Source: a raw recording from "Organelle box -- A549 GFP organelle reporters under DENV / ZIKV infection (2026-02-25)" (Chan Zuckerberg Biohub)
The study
Live A549 human lung adenocarcinoma cells, each well carrying one GFP-tagged organelle marker (EDC4, MAP1LC3B, NCLN, ATP1B3 or GOLGA2), were imaged in 3D every 6 h on a spinning-disk confocal, in two uninfected wells, one Dengue-virus well and one Zika-virus well per marker.

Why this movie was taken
It is one field of the Zika well (D5) for GOLGA2, a Golgi apparatus marker, within a collection made to film organelle reporters with and without virus. Left: GFP-GOLGA2, maximum projection, which may not span the full cell depth; gamma 0.7, fixed contrast, brightest parts can saturate. Right: label-free phase, one plane, same field. Four frames, at 0, 6, 12 and 18 h after the first; 0.352 µm per pixel. Virus was added a few hours before filming; exact time and dose are not given. No channel reports which cells are infected, and only a minority of cells appear to carry the tag. Cells can move, divide or detach unseen between frames. No correction for bleaching, drift or focus. The field was not chosen for what it shows and may be uneventful.

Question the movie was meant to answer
In a Zika-exposed well, do the GOLGA2 signal's shape, position or brightness and the cells' appearance in phase change over 18 h, or stay the same?

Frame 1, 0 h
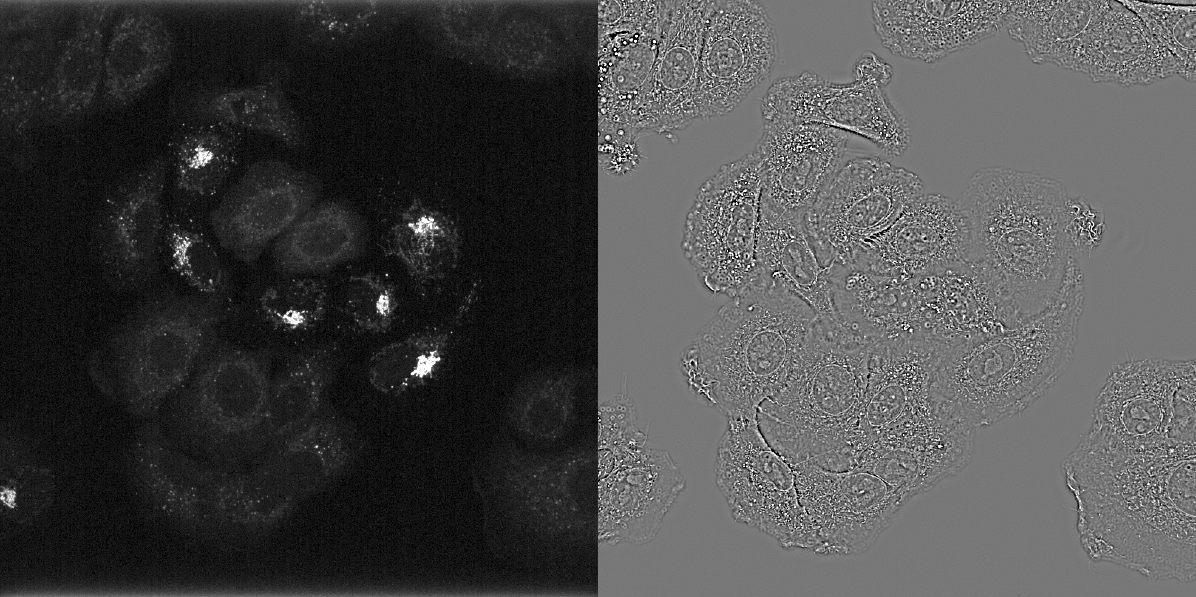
These A549 cells form flat epithelial islands, and a minority carry GFP-GOLGA2 (GM130), a cis-Golgi matrix protein. GM130 helps tether vesicles arriving from the ER and link Golgi stacks into a ribbon, which dynein normally gathers along microtubules near the centrosome. Zika virus depends on this pathway: in other work its genome replicates on remodelled ER, its particles bud into the ER lumen, and they mature through the Golgi, where furin cleaves prM. The experiment asks whether exposure disturbs the ribbon or the cells' health.

At this point the Golgi is still largely gathered in the tagged cells. Six cells in the central island, and one in a neighbouring island, hold a dense cluster to one side of the nucleus, with scattered puncta that are probably peripheral Golgi elements or transport intermediates. The clusters range from tight to looser and more granular, and one cell also has a fine network spreading from its cluster, perhaps tagged protein on other membranes. The dim haze around dark nuclei in other cells is probably autofluorescence or very weak expression.

Most cells are spread and attached, with clear nuclei and nucleoli; a few granular cells and blebbed clumps at the edges could be ordinary stress or death. Nothing here identifies an infected cell, and a few hours may be too early for visible damage.

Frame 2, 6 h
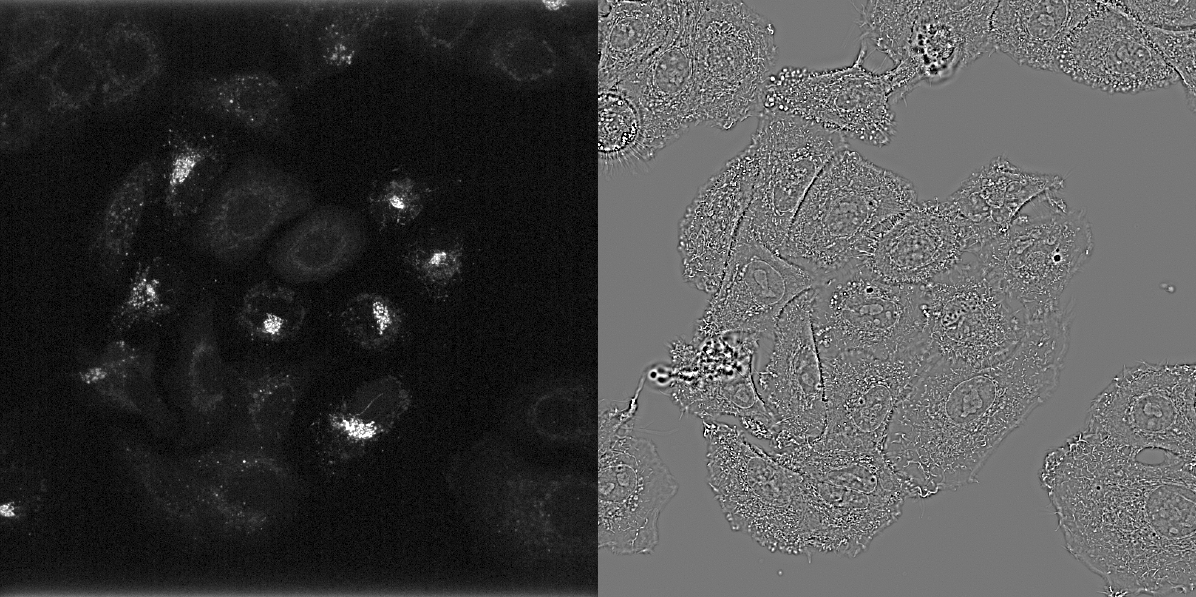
The Golgi survives this interval as a gathered organelle in the brightly tagged cells, while the island keeps remodelling. The cell with the fine network has probably divided unseen: two smaller neighbours now occupy its place, each with a compact cluster and a similar faint network. In other work, mitotic CDK1 phosphorylates GM130 and the ribbon disassembles, then rebuilds in each daughter (PMC9263219); two juxtanuclear clusters here fit a completed rebuild.

In the large cell at the island's edge, the cluster has swung roughly 120° around the nucleus, perhaps following its centrosome as the cell repolarised or the nucleus turned. A fine GOLGA2-positive strand about 12 µm long now crosses that nucleus, possibly a Golgi tubule above or below it. One cell on the other side has a looser Golgi, its largest piece falling from about three quarters to under half of the bright area; the other clusters stay largely in one piece, so there is no shared trend toward fragmentation.

Phase shows a new blebbed, granular mass on the island's margin, probably a dying cell. It carries a tight group of GOLGA2 puncta and lies over a weakly tagged cell whose nucleus still looks intact, so it may have come from elsewhere. A second granular mass with puncta has appeared on the island above. A cell in another island has rounded smoothly with radiating retraction fibres, which fits mitosis better than death. Zika cannot be singled out for any of these.

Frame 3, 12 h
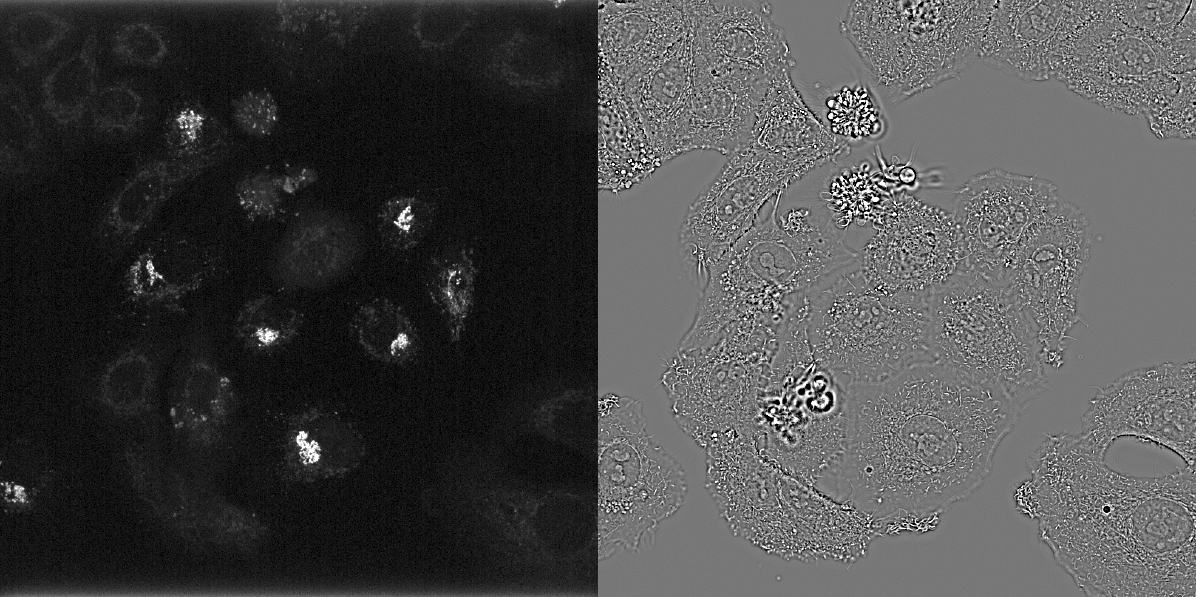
Cell loss becomes the main change, while the Golgi of most brightly tagged cells stays gathered. Two compact, heavily blebbed bodies now stand at the island's upper edge, where two weakly tagged cells were spread at 6 h; those cells have probably collapsed and are dying. A third blebbed mass with GOLGA2 puncta lies over a spread, weakly tagged cell in the lower island. The marginal mass of 6 h is gone from its place about 35 µm away, so this is probably the same dead material carried inward, though a new death is possible. Blebbing like this fits actomyosin contraction during apoptosis. Caspases cleave golgins in other work (PMC4635215), but the puncta do not show a Golgi being dismantled here: the collapsed cells had no bright cluster beforehand, and rounding alone concentrates puncta in a projection. Zika could be the cause, but so could ordinary death.

Among the survivors, the central cells keep juxtanuclear clusters, and the large cell's has become slightly more compact. The two presumed daughters diverge: one has a tight, ribbon-like Golgi, while the other has elongated and its Golgi has loosened into strands, spreading to about twice its earlier radius, perhaps stretched by its shape change. One tagged cell has moved outward as the island joined its upper neighbour, carrying its cluster along. Golgi loosening therefore appears in an attached, living-looking cell, with no shared trend across this field's survivors.

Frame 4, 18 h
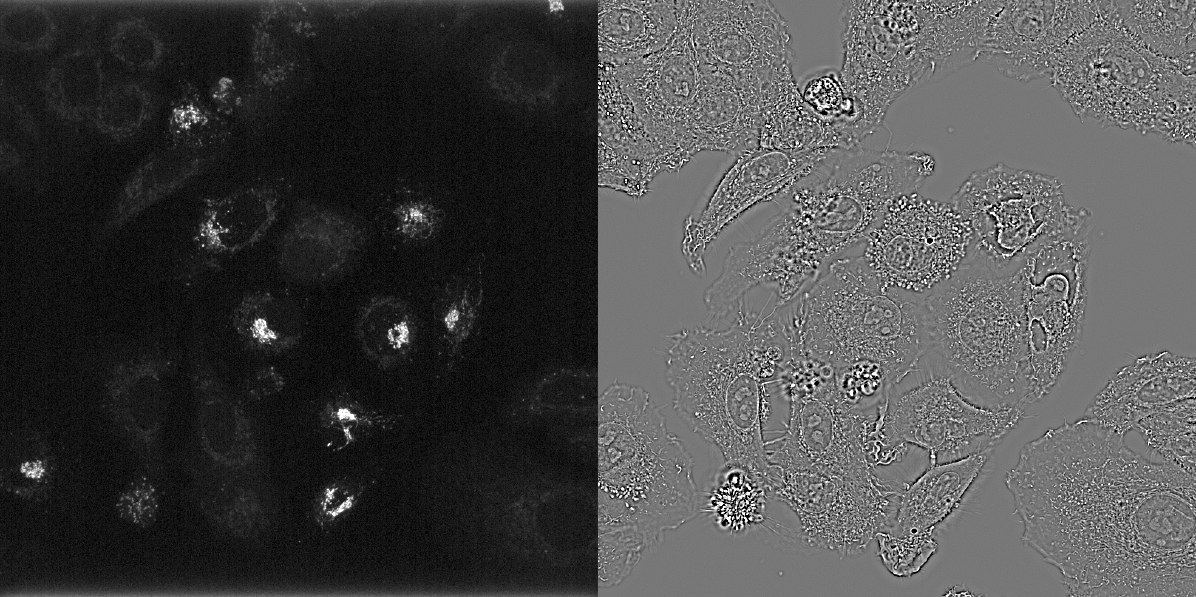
The system is still proliferating as well as losing cells. The large edge cell has probably divided unseen: two smaller, angular cells, still close together, fill its place, each with a bright GOLGA2 cluster. The two clusters together hold roughly as much bright signal as the parent's did, as expected if its Golgi was shared out. They are extended, one trailing strands and the other in elongated pieces beside the nucleus, which may reflect incomplete ribbon reassembly or stretching as the daughters respread.

The earlier sister pair has partly swapped states. The elongated cell's Golgi has recompacted into essentially one piece, while its sister's has loosened more mildly into a radiating, granular cluster. Such loosening is therefore reversible, at least in one cell. Both show sharp new contours around the nucleus in phase, perhaps thickening, membrane folds or vacuoles; Zika causes ER-derived vacuoles in other work (PMC6971992), but this is not diagnostic.

Death continues too: a blebbed cell with scattered GOLGA2 puncta appears at the lower margin, where a weakly tagged cell was spread. The lower island's blebbed mass has given way to smaller bodies, one with faint puncta. One upper body has gone and a tagged neighbour has probably moved about 25 µm into the space. A weakly tagged cell on the upper left has shrunk to a bright-edged spindle, and another beside the sisters has become densely granular, so some surviving cells also look altered. The central cells keep dense juxtanuclear Golgi, so 18 h brings no shared collapse; without an infection marker, Zika's effect remains unresolved.

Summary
A549 cells build their Golgi from stacks that GM130 (GOLGA2) helps link into a ribbon, normally gathered near the centrosome by dynein. Zika particles mature through this organelle in other work. At 0 h the brightly tagged cells hold dense clusters beside the nucleus, with scattered puncta. By 6 h one cell has probably divided into two neighbours, each with a gathered Golgi. The large edge cell's cluster has swung about 120° around its nucleus, and a blebbed mass with GOLGA2 puncta marks probable death at the margin. By 12 h two weakly tagged cells at the upper edge have probably collapsed into blebbed bodies, and a blebbed mass lies within the lower island. One presumed daughter's Golgi loosens as the cell elongates. By 18 h that Golgi has recompacted and its sister's has loosened mildly. The large cell has probably divided, another blebbed cell has appeared, and some survivors have retracted or turned granular. Central cells keep juxtanuclear clusters throughout, so division, movement and death proceed around a Golgi that mostly stays gathered.

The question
The GOLGA2 signal changes in individual cells, but not in a shared direction. Clusters shift position, loosen or recompact, while the central cells keep dense juxtanuclear Golgi in all four frames. The field's total bright signal stays within about 12% of its starting value, although saturation, projection and possible bleaching limit that judgement. Phase changes more: blebbed bodies are present at 6, 12 and 18 h, and sharp contours appear around two nuclei at 18 h. Two other fields of this Zika well also contain blebbed bodies, whereas three fields from two uninfected wells show round, dividing-type cells but no comparable large blebbed masses. That makes a virus-linked rise in death plausible, but one Zika well and no infection marker cannot establish it. In other work GM130 spreads out in Zika-infected Vero and BHK cells at 48 h (PMC8648732), so 18 h of filming may simply be too early for a Golgi effect.

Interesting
1. The presumed sister cells partly exchange Golgi states between 12 and 18 h. Ribbon compactness may follow cell shape and microtubule organisation, rather than mark irreversible damage. I am moderately sure of the change, less of identity and cause. Imaging every 10 minutes with microtubule and centrosome markers would test it.

2. Both presumed sisters show sharp perinuclear contours at 18 h, absent at 12 h. These could be vacuoles, membrane folds or thickened cell edges, perhaps reflecting an inherited state or infection. Similar looping contours occur at a cell's free edge in one uninfected field, which slightly favours folds. I am confident of the appearance, but not its nature. ER and plasma-membrane dyes, 3D imaging and later staining for Zika envelope protein or dsRNA would distinguish these.

3. Blebbed bodies carry scattered or grouped puncta at 6, 12 and 18 h, while most brightly tagged neighbours keep clusters. Golgi dispersal may accompany apoptosis and not precede it. Confidence is low, because no brightly tagged cell was seen to die, and the cells that collapsed had no bright cluster beforehand. A live caspase reporter, caspase inhibition and more matched uninfected wells would test order and cause.

